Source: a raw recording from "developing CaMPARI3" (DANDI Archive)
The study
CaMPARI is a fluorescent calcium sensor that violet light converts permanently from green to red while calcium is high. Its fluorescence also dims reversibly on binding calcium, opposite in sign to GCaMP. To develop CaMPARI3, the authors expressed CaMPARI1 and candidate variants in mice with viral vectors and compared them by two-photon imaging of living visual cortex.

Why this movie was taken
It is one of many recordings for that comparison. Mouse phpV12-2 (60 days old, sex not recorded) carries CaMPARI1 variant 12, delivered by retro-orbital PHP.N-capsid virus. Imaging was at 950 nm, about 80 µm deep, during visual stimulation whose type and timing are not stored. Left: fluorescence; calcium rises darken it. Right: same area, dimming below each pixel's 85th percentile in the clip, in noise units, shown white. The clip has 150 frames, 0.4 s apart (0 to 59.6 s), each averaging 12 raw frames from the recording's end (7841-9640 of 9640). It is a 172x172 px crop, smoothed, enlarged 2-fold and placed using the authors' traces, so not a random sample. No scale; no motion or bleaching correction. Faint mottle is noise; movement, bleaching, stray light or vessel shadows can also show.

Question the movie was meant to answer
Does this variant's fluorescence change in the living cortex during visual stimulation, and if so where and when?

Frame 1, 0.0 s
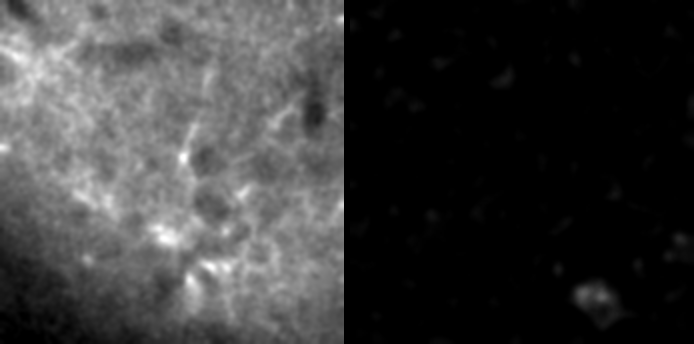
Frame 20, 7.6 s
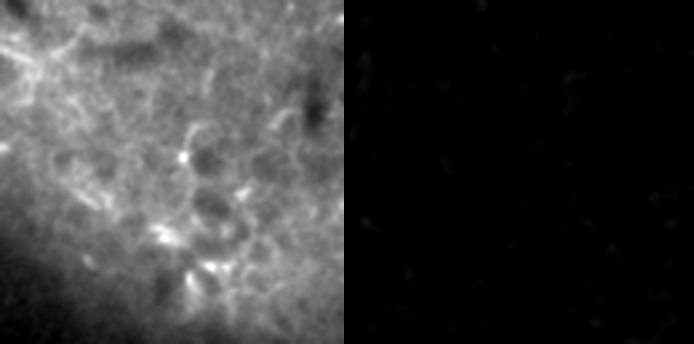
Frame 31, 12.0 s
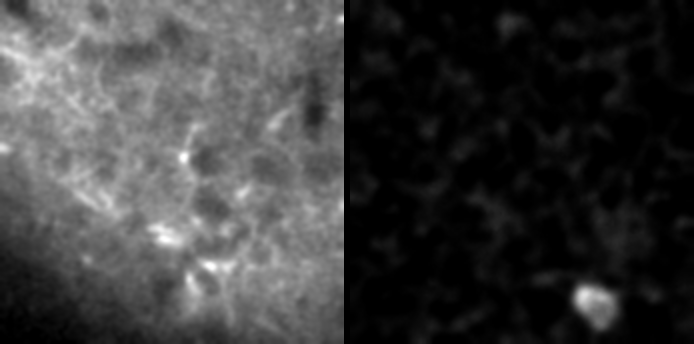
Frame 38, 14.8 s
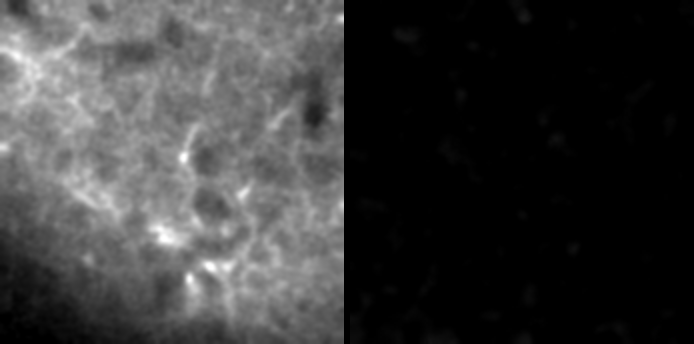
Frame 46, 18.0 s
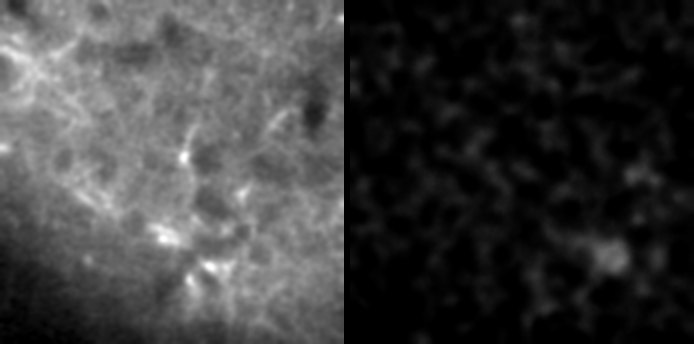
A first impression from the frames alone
Neighbouring neurons take turns in blocks of about two 8 s cycles. Frames: lower cell active 0-14 s, upper 16-28 s, lower 32-46 s, upper from about 56 s, with no clear strong response of both at once. Inference: complementary stimulus preference is the simplest reading, with each cell driven by two adjacent stimuli; mouse visual cortex is known to mix preferences between neighbours. Alternatives are mutual suppression through local interneurons, or chance with so few events.

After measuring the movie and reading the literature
Two neighbouring neurons dim in different stimulus cycles
In one minute of recording, two neurons about one and a third cell widths apart dimmed in different 8-second cycles, which fits two cells preferring different visual stimuli, although the stimulus log needed to prove it is missing.

The test that would decide this, comparing responses with the logged stimulus over all repeats, cannot be run: the log is not stored and only 60 s of 321 s is available. A second test came out against a strong claim: equal avoidance arises in about 10% of time shifts, so 'taking turns' is a fair description but not an established rule.

What is seen: two neurons in superficial mouse visual cortex, about 1.3 soma diameters apart, dim in different 8 s cycles. After neuropil subtraction the lower cell responds in 4 of 8 cycles by 5-10%; the upper responds in 2 of 8 by 7-8%, and weakly in one or two more near the end. No frame of 150 has both above 2%. The image does not drift, no frames repeat and the dimming maps are two separate cell shapes. Averaging, smoothing and crop choice could not create the alternation, but the excerpt was chosen for a large dip. Without neuropil subtraction the frame correlation is 0.03 rather than -0.20, because surrounding tissue dims in both blocks.

What is inferred: different stimulus preferences. Five of seven rises fall within 0.4 s of a grid got by dividing the recording into 40 equal cycles; two do not, one missing by 2.9 s. Both cells resemble themselves four cycles later better than under any of the other 104 pairings, as expected if eight directions ran in order and four steps reverses a direction. They would then prefer orientations about 88 degrees apart. A study of the parent sensor used eight directions, 4 s gratings, 4 or 8 s grey and five repeats. But the four-cycle repeat fails in 3 of 4 cells in other movies, and the 241-frame rhythm is clear in only one other recording. The orientation version is therefore likely, not shown.

Mutual suppression has no support: neither cell falls below its between-cycle level while the other is active, and an injected 1% drop in the upper cell would have been detected. In the only other movie with two separable responding cells, joint activity is at chance (14 frames against 13.3 expected).

Mixed preferences among neighbours, with weak clustering, are already known in mouse visual cortex (PMC4974656; PMC5078743), and stimulus-tuned CaMPARI dimming is published (PMC9871923, PMC6202339). What is left is one more example, in one pair of cells with a new variant.

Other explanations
1. Coincidence in one pass (about 15% for the complementary pattern): p = 0.09-0.11 for zero overlap, 2 of 8 cyclic shifts as negative. It remains open; it does not explain the timing of the rises.
2. Mutual suppression (about 3%): the silent cell should fall below its between-cycle level. Upper is +0.26% during lower events against -0.25% in gaps; lower +0.22% during upper events against +0.05%. Injecting a 1% suppression into the upper cell turned its difference from +0.51 to -0.44, outside the 5-95% shift range of 0.26 to 2.06, so about 1% would have been seen; a cell already at its calcium floor could not show it.
3. Movement, focus or neuropil artefact (about 2%): flat registration and cell-shaped maps; neuropil dims in both blocks.
4. Spontaneous alternation unrelated to the stimulus (under 5%): does not predict rises on the 8 s grid, but cannot be excluded without the log.

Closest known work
Nearest for the biology: PMC4974656 (opened): tuning in mouse V1 is diverse among nearby cells with weak clustering (length constant 38 um). Same: neighbours may differ in preference. Differs: GCaMP6f, population statistics, alert mice.
PMC5078743 (opened): orientation preferences mixed salt-and-pepper horizontally, weak clustering in minicolumns. Differs: dye imaging, many pairs.
Nearest for the method: PMC9871923 (opened): CaMPARI1 dimming to 8-direction gratings at 950 nm, 30 frames/s. Differs: CaMPARI1 and CaMPARI2, not variant 12.
PMC6202339 (opened): CaMPARI2 dimming to 8 directions, orientation selectivity index. Differs: CaMPARI2, 8 s blank.
Left as new: only that one pair of cells expressing variant 12 shows it.

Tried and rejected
Drift, repeated frames and neuropil leakage as causes. Suppression of the silent cell (none, with an injected 1% detectable). A general alternation rule (0 of 1 other pair). A common 241-frame cycle in every movie (the field peaks at 248 in the main movie and 242 in rec_15978940, 216-294 in the others). A general four-cycle repeat (1 of 4 cells elsewhere). Limits: 8-bit contrast-scaled, smoothed video; one stimulus pass; grid phase and k/k+4 test chosen after seeing the traces.

